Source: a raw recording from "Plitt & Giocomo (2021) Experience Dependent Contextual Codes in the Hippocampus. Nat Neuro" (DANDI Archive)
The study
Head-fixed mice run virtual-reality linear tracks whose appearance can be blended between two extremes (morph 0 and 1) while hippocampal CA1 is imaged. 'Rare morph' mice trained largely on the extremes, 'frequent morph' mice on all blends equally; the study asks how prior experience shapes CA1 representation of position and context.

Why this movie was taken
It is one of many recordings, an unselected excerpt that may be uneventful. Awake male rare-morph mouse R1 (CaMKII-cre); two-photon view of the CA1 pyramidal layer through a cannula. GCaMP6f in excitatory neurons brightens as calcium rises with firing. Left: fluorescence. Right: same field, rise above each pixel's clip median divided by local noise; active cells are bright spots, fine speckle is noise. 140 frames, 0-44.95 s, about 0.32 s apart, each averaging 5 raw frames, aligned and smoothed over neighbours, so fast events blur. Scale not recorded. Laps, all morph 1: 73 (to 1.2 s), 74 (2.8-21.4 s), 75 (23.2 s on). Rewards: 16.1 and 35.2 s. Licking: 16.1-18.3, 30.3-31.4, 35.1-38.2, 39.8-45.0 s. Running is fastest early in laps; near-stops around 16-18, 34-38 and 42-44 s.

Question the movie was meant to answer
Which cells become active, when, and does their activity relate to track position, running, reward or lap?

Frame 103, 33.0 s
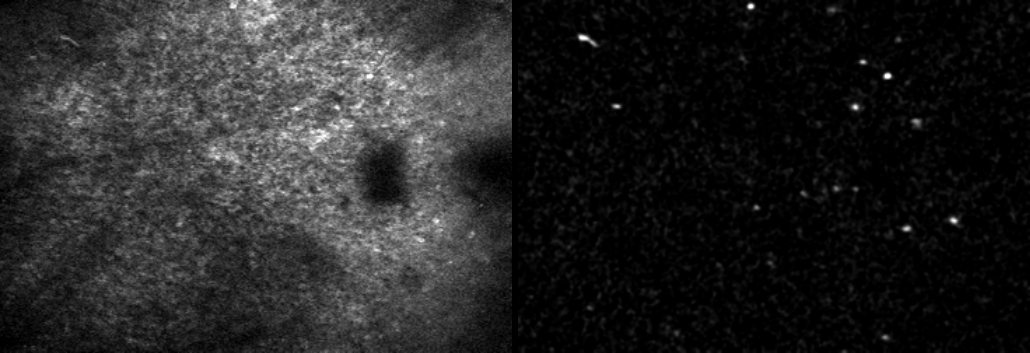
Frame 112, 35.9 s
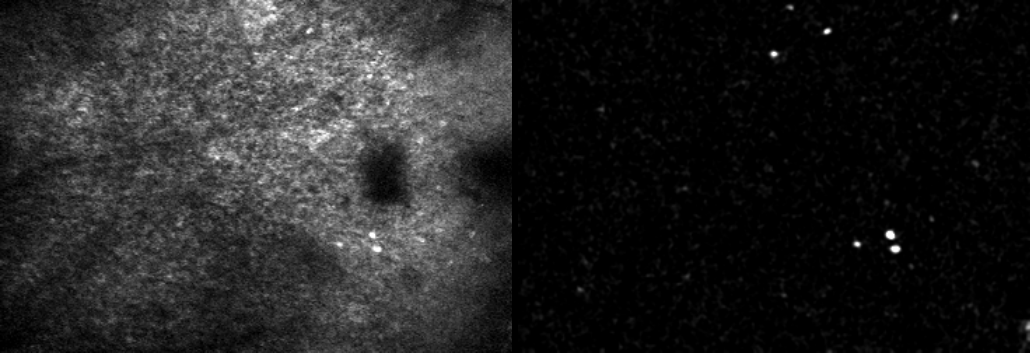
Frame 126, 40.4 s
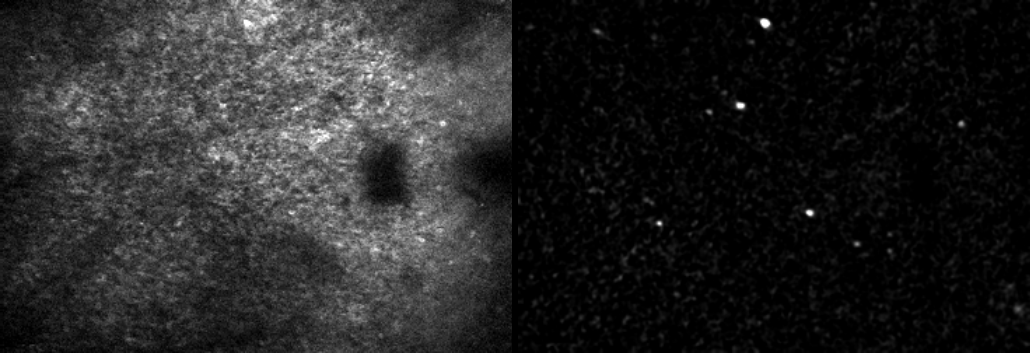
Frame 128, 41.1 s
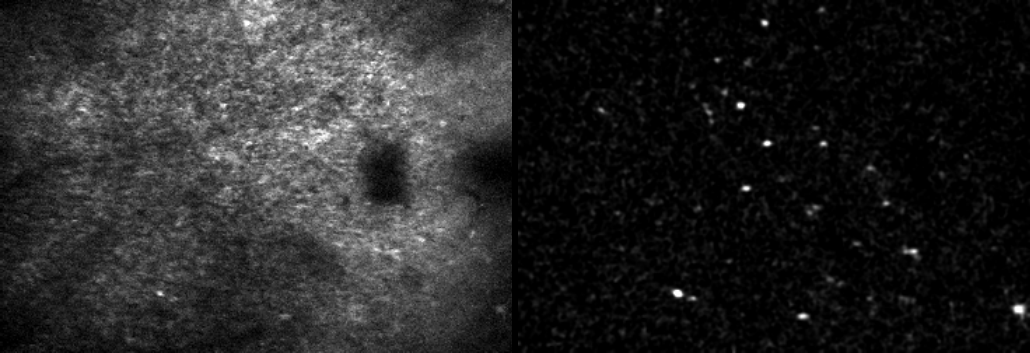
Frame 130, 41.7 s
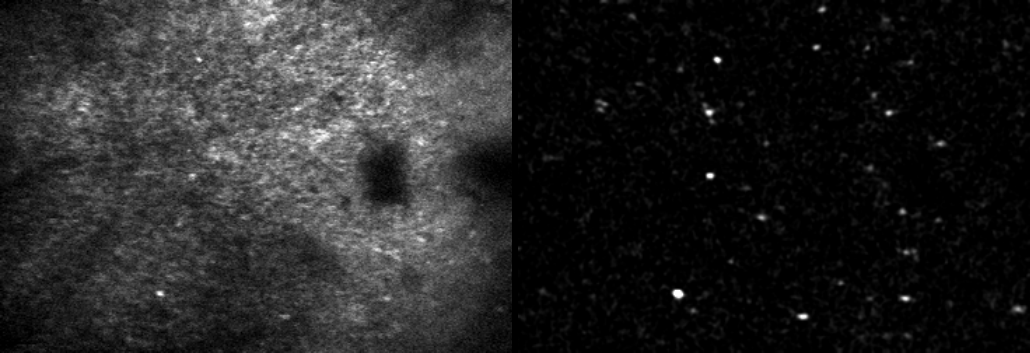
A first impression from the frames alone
A distributed set of cells fires, drops out and returns together while an adjacent cell fires through the pause. Frames: at 35.9 s the upper partner of the pair below the gap, its side neighbour and upper-field cells are active. At 37.2 s most of that set is faint or silent while the adjacent lower partner stays bright. At 38.5 s the upper partner, the neighbour and the upper-field spots are back in the same places and the lower partner is off. The set therefore returns about 2.6 s later at nearly one location, and immediate neighbours show opposite timing. Calcium clearance alone cannot produce a rebound. Inference: two alternating assemblies during immobility, perhaps marking consumption onset and offset (licking 35.1-38.2 s), small posture changes, or awake reactivation. The notes describe rebounds but do not treat the distant cells as one co-returning ensemble.

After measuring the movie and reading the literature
Four cells fire twice during one pause
During one pause at a reward, four scattered cells in a mouse's hippocampus lit up, faded and lit up again two to four seconds later, but they did not do this at the clip's two other pauses, and the timing is no tighter than independent cells could give by chance.

First, what failed: the same cells do not repeat their two-peak firing at either of the clip's two other stops, none shows stable tuning to this place, and the cause of the return cannot be tested with 2 s speed means and no face, pupil or LFP record.

What is seen is solid but small. A mouse reaches about 360 cm, is rewarded at 35.2 s and licks until 38.2 s. Four cells peak at frames 110-112, dim at 116-117 and peak again at 118-121 in the fluorescence panel. Three dim almost fully, the upper partner only partly. An adjacent cell fires once, from 111 to about 118. More broadly, 7 of 13 cells active at arrival return. The image plane, static structures, lateral shift and neuropil do not follow the dip, and the averaging and smoothing created a false dip from one burst in only 1 of 4,000 simulations. A decaying calcium signal cannot rise again, so the second rise is new activity.

Two alternating assemblies are not supported. The second set is one cell with one transient. Another bright cell never returns, three have dips at other times, and rebounds run over a second or more. In a pause this short, four of seven dips coincide within three frames in 62% of random draws, and the shuffle across the clip gives p = 0.14. The group is silent at the first reward, and its three matched members are inactive in the other session of this mouse.

The reading I favour, at 45%, is that separate cells belonging to this stop fire on arrival, quieten at the stillest moment and fire again as the animal stirs. The dips lie in the slowest bin, the returns near lick end, at almost constant location. Across six movies dips favour slow time (39 v 24.4, p = 0.01), but this was chosen after looking and vanishes at a lower event threshold. Clusters also occur during running. Only 3 of 12 stops hold such a cluster, and the strongest other one, in mouse R4, coincides with a change in image plane, so I do not count it. Chance alignment, at 35%, remains close behind.

The nearest opened paper, PMC13400744, reports that about half of CA1 place cells raise firing at transitions to active immobility at the current location, while the rest do not. The episode here would be one example of that kind, if the cells were place cells, which is not shown. The source paper could not be opened.

Verdict: the observation is confirmed for four cells in one pause; the ensemble interpretation is not supported.

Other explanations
(a) Chance alignment of independently firing cells in a short pause, about 35%. For: four of seven troughs within 3 frames arises in 62% of random draws; clip-wide shuffle p = 0.14 and 0.11-0.91 at z 4-6; 8 cells in both periods v about 9.6 expected in the 19-cell pool, a pool conditioned on activity. Against: at z 3 the clip maximum is above shuffles (p 0.00-0.06), but that cluster is at frame 126, not here; in-window correlations reach 0.76-0.87 for three pairs, chosen after looking.
(b) Lick or consumption onset/offset cells, about 8%. For: licking runs 35.1-38.2 s. Against: silent at the first reward with licking at 16.1-18.3 s.
(c) A unit that returns together, or two alternating assemblies, about 6%. For: the in-window correlations. Against: rebounds spread over 1 s or more, several cells break the pattern, the supposed second set is one cell firing once, correlations outside the window are -0.17 to 0.38, no repeat.
(d) Awake ripple reactivation, about 4%. For: near-immobility. Against: transients of 1-2 s with a 1 s spread; cannot be tested without LFP.
(e) Artefact (axial motion, brightness, neuropil, smoothing), about 2% in the main clip: all controls negative and the adjacent cell stays bright. It is NOT excluded for the R4 look-alike.

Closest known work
Nearest opened: PMC13400744 (Sartorato et al. 2026), keyword passages read. Same: head-fixed mouse CA1 place cells encode the current location during immobility; 81 of 166 raise firing at whisker-pad motion onsets, 85 do not; ripples are mostly in quiet immobility. Differs: electrophysiology, braked stops, face and pupil recorded, cells proven to be place cells. Left as new: only one calcium example of two-peak firing in a reward pause, without proof of place tuning or state change.
PMC12229899 (Sosa, Plitt & Giocomo 2025), opened at keyword passages: CA1 sequences relative to reward, dense after the reward zone start, tested against speed. Differs: no two-peak pause in the passages read.
PMC12517686, opened at keyword passages: CA1 synchrony in about 25 ms windows in immobility and locomotion. Differs: much finer time scale.
PMC5697915, abstract only, not opened: awake replay on arrival and before departure favours cells of the current trajectory. Differs: fast replay.

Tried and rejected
- Artefact causes of the main dip: none found.
- Same cells at other stops: 16-18 s (z at most 2.1) and 42-44 s (at most 1.5) negative. In rec_15970431 six of seven positions matched (0.79-0.86); the three matched returners stay at z 2.0-3.7; the lower partner alone fires, mainly at frames 86-92 in the second reward stop (z 21.8).
- Tight synchrony v shuffles: not significant for this cluster.
- Slow-time link: significant at z 4-5 and 6 in most settings, lost at z 3; post hoc, with events not independent.
- R4 as an independent repeat: its cluster passes shuffles at z 4-6 (p mostly 0.00-0.04), but at z 3 does not (0.08-0.25), and image-plane change makes it unsafe. I withdraw it as clean support.
- Correction to my first version: clusters in other movies are not limited to 3-4 cells. F2 has six troughs in 3 frames while running at 58 cm/s (p = 0.15) and R4 has five at 20 cm/s.

